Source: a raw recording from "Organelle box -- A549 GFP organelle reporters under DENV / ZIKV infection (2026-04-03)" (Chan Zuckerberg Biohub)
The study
Live A549 human lung adenocarcinoma cells, each well carrying one GFP-tagged organelle marker, were imaged in 3D every 6 h on a spinning-disk confocal, in two uninfected wells, one Dengue-virus well and one Zika-virus well. The collection allows organelles and cell shape to be compared between conditions.

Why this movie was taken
It is one of 9 Zika fields with this marker, all from well D1; there are also 18 uninfected fields (wells A1, B1) and 8 Dengue fields (well C1). Fields of one well may overlap and are not independent replicates. Left panel: GFP-tagged LAMP1, a lysosome marker, as a maximum projection that may not span the whole cell depth, gamma 0.7; the brightest parts can saturate. Right panel: the same field in label-free phase, one plane. Scale 0.352 µm per pixel. There are only 4 frames, at 0, 6, 12 and 18 h after the first frame; filming began a few hours after virus was added, dose not given. No channel shows which cells are infected. Bleaching, drift and focus are uncorrected, and cells can move, divide or detach unseen between frames.

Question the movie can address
Do the LAMP1 signal, cell shape or cell number change over 18 h in a Zika-exposed well, and does any change differ from that in uninfected wells?

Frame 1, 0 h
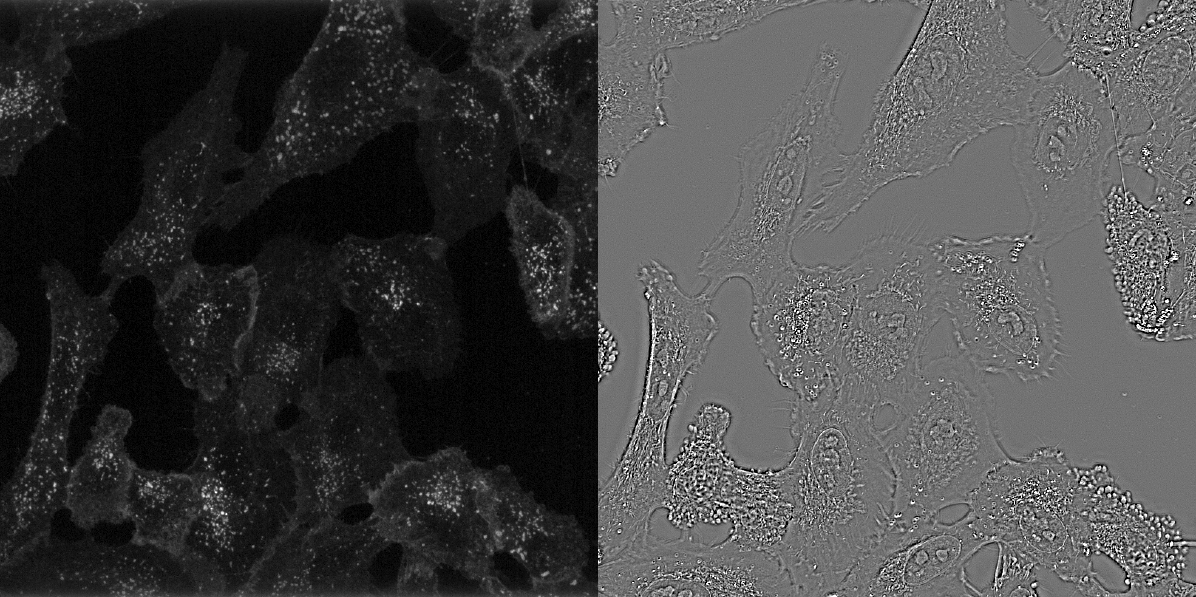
These A549 lung cancer cells carry GFP-tagged LAMP1, a heavily glycosylated protein of the late endosome and lysosome membrane. Lysosomes receive endocytic and autophagic cargo and degrade it at low pH; motors carry them along microtubules, dynein toward the cell centre and kinesins outward, so their distribution reflects transport and nutrient state. Zika meets this system early: in other work it enters by endocytosis and fuses in acidified endosomes, then replicates on remodelled ER, and cell damage usually comes a day or more later. The experiment asks whether lysosomes, cell shape or cell number change meanwhile.

A few hours after virus addition, most cells are flat, attached and in contact with neighbours, with gaps still open for spreading. LAMP1 marks many separate puncta: some cells gather them near the nucleus, as in the central cell of the close-up, while the large elongated cell above scatters them widely. Fainter LAMP1 over cell bodies and edges probably includes some at the plasma membrane, where the protein can pass during trafficking or after lysosome fusion. A few compact cells are coarsely granular in phase, perhaps stressed or simply thicker. With no infection marker, this variety cannot be assigned to Zika; it is the baseline.

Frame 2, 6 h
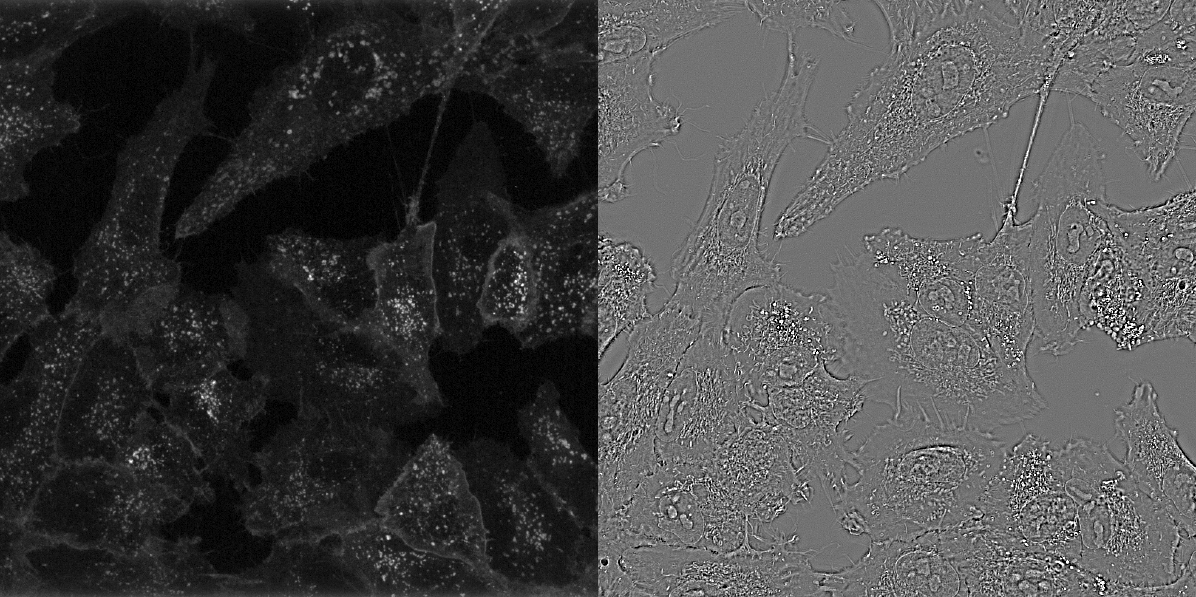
The cells have spent these six hours migrating and spreading, with no sign of collapse: they now cover about 78% of the field, up from 68%. In the lower left, cells have closed the large gap beside the long narrow cell and now touch or overlap, though a smaller space has opened nearby. Fine LAMP1 lines where cells meet are probably plasma membrane protein seen edge-on or doubled at the contacts. A long, taut strand, with roughly 45 µm of it spanning open space, links a central cell to neighbours above, probably a tail stretched as cells moved apart, though a late division bridge is possible.

LAMP1 stays in discrete puncta, and one recognisable cell has rearranged them. The large elongated cell, whose puncta were scattered at 0 h, now carries a ring of them around its nucleus, which suggests net inward transport, although a change of cell thickness or focus could contribute. Other cells remain scattered or clustered, so there is no shared shift across the field.

The lower-left area that held coarsely granular, compact cells now holds flatter ones, but a compact granular cell at the right persists and is rich in LAMP1. Granularity is therefore not always brief, and six-hour gaps prevent secure tracking. Without an infection marker, none of this can be ascribed to Zika; ordinary A549 motility would suffice.

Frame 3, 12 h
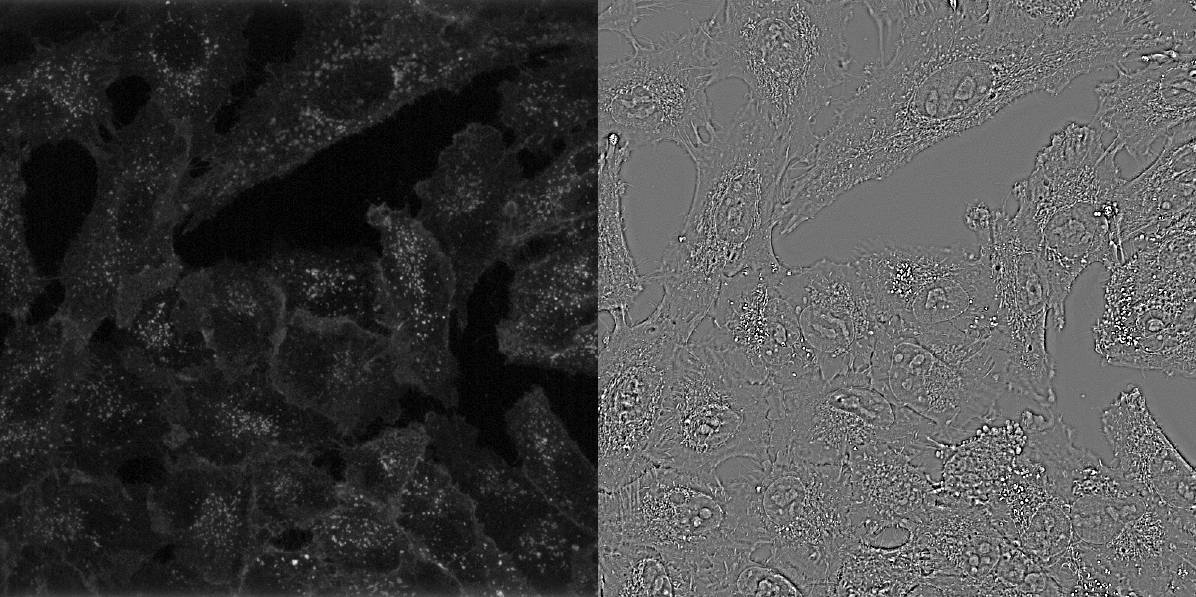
The cells keep migrating and filling space, and a cell can rearrange its lysosomes without growing longer. The central cell tethered by the strand at 6 h has probably let go: the strand is gone, and what seems to be the same cell ends in a rounded knob, as a recoiled tail would. That favours a stretched tail over a division bridge, though neither is proven. Its LAMP1 puncta, previously packed into about 20 µm beside the nucleus, now form a column about 40 µm long that runs past a narrower nucleus. The cell body is still about 65 µm long, so elongation does not explain the column; reorganised microtubules or a squeezed, displaced nucleus might.

Cells on the left are more continuous, while a gap has opened beside the central cell as its right-hand neighbours separated. One lower-right patch has become coarsely granular in phase, perhaps a stressed cell or piled-up cells. It carries about 30% more LAMP1 than the rest, with more puncta but not brighter ones, as a thicker cell would in projection. The brightest puncta across the field are about a third dimmer than at 0 h, yet the diffuse LAMP1 between them has held steady. Uniform bleaching therefore fits poorly, and focus or cell flattening is more likely. There is no widespread rounding or loss, and nothing here distinguishes Zika from ordinary motility.

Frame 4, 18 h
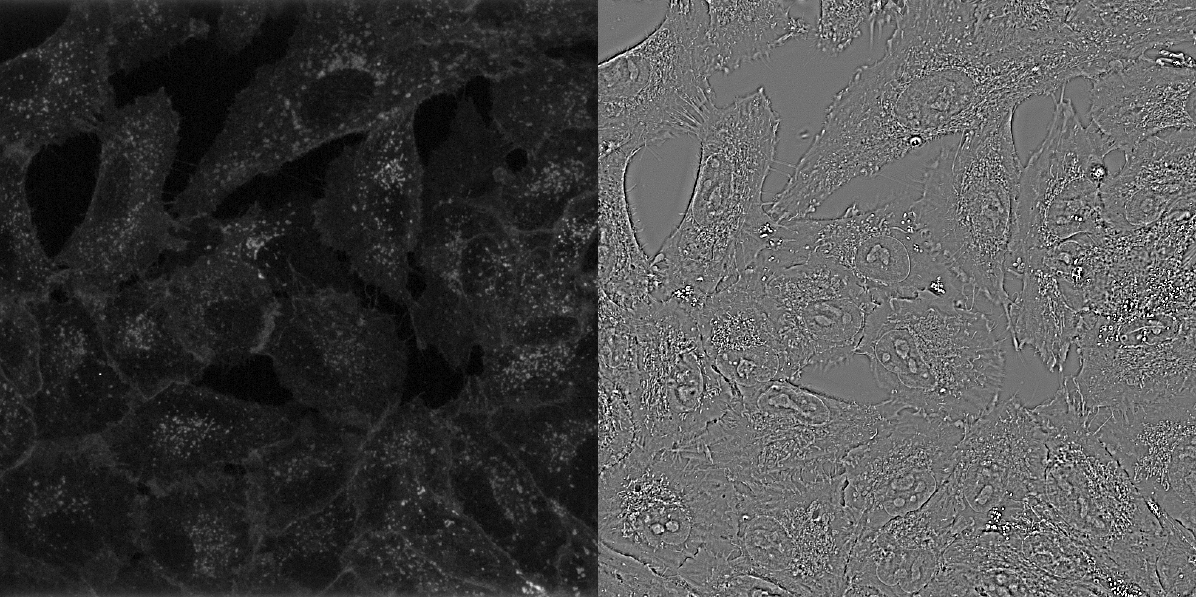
The cells are still exchanging neighbours rather than failing, and now cover about 92% of the field. What appears to be the central columnar cell has moved about 30 µm up to the large elongated cell and spread a broad, thin sheet into the gap. Its lysosomes have regrouped: the column of LAMP1 puncta is now a dense cluster at one end of the nucleus, with others scattered around it. The column was therefore temporary if this is the same cell. The regrouping came with movement and a new lamella, so repolarisation of the microtubule array is a plausible cause, but nothing here reports microtubules.

The broad cell below has pulled away from its neighbours, leaving fine LAMP1-lined threads, probably retraction fibres carrying plasma membrane LAMP1. Cells on the right have largely closed their gap, while new spaces open elsewhere. The coarsely granular lower-right patch now holds flatter cells with visible nuclei, so lasting stress there looks less likely, though unseen detachment or replacement remains possible. Crowded cells at the right edge remain coarsely granular.

By 18 h there is no widespread rounding, obvious cell loss or shared lysosome shift. The brightest puncta are about 40% dimmer than at 0 h while diffuse LAMP1 is unchanged; uninfected fields dim in the same direction, by 20 to 31%. None of this excludes infection: in other work wild-type A549 cells kept normal confluency for six days after low-dose Zika (PMC7349056).

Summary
Lysosomes degrade endocytic and autophagic cargo, and motors carry them along microtubules, so their layout reflects transport and cell organisation. At 0 h, these A549 cells were mostly flat and attached, with large gaps between them. LAMP1 puncta were gathered near the nucleus in some cells and scattered in others. By 6 h the cells had closed the lower-left gap, the large elongated cell had gathered a ring of puncta around its nucleus, and a long strand, probably a stretched tail, joined a central cell to others above. By 12 h the strand was gone and what appears to be the same cell ended in a knob, with its LAMP1 puncta in a column. By 18 h that cell had probably moved up and spread, and its puncta had regrouped beside the nucleus. Meanwhile the cells filled much of the open space, while contacts broke and re-formed. Two patches of coarsely granular cells were later occupied by flatter ones, but granularity persisted at the right. Lysosomes stayed punctate throughout, with no field-wide move inward or outward.

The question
Change over time: yes. Cells covered about 68% of the field at 0 h and 92% at 18 h, through migration and spreading without widespread rounding. About 15 nuclei could be read at 0 h and 21 at 18 h, but compact cells hid several at 0 h, so cell number is not securely measured; division and entry from outside could both contribute. The brightest LAMP1 puncta lost about 40% of their contrast while diffuse LAMP1 held steady, which points to focus or cell flattening more than to uniform bleaching.

Difference from uninfected wells: none could be established. Cover rose in three uninfected fields (47 to 69%, 60 to 93%, 65 to 80%) as in this and two other Zika fields (54 to 73%, 47 to 71%). Brightest-punctum contrast fell 20 to 31% in the uninfected fields and 13 to 43% in the Zika fields, so the ranges overlap. Coarsely granular cells, stretched strands and LAMP1-lined edges also occur without virus. The Zika fields come from one well with no infection marker, so a subtle effect or uninfected cells cannot be excluded.

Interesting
Single cells rearranged their lysosomes between frames. The elongated cell, identifiable throughout, went from scattered puncta to a ring around the nucleus within 6 h. The apparent central cell went from packed (6 h) to a column (12 h) to a cluster beside the nucleus (18 h), and the column formed without the cell lengthening. Microtubule or centrosome reorientation during migration could cause this. Confidence is moderate for the layouts, low for the mechanism and for the central cell's identity. Imaging every few minutes with labelled tubulin, with and without nocodazole, would test it.

Faint LAMP1 outlines edges, contacts and the threads at 18 h, and edges in uninfected fields too. Plasma membrane LAMP1 is likely: in HeLa cells most newly made LAMP1 passes through the plasma membrane before reaching lysosomes (PMC13193097). Lysosome exocytosis, overexpression of the tag or membrane overlap could contribute. Moderate confidence; surface staining for LAMP1 in unpermeabilised cells, including untagged ones, would test it.

Coarse granularity marks compact cells at 0 h, a different patch at 12 h and the right side at every time. These cells usually carry more LAMP1 than their neighbours, from about 15% more to roughly double, probably because thicker cells add signal in projection. The granules might be surface blebs, lipid droplets or other vesicles. Similar cells in uninfected wells, one granular in all four frames, argue against a Zika-specific state. Confidence is moderate for that, low for reversibility, because replacement of cells is possible. Frequent imaging with lipid-droplet and membrane dyes, then Zika envelope staining, would separate these and test any link to infection.

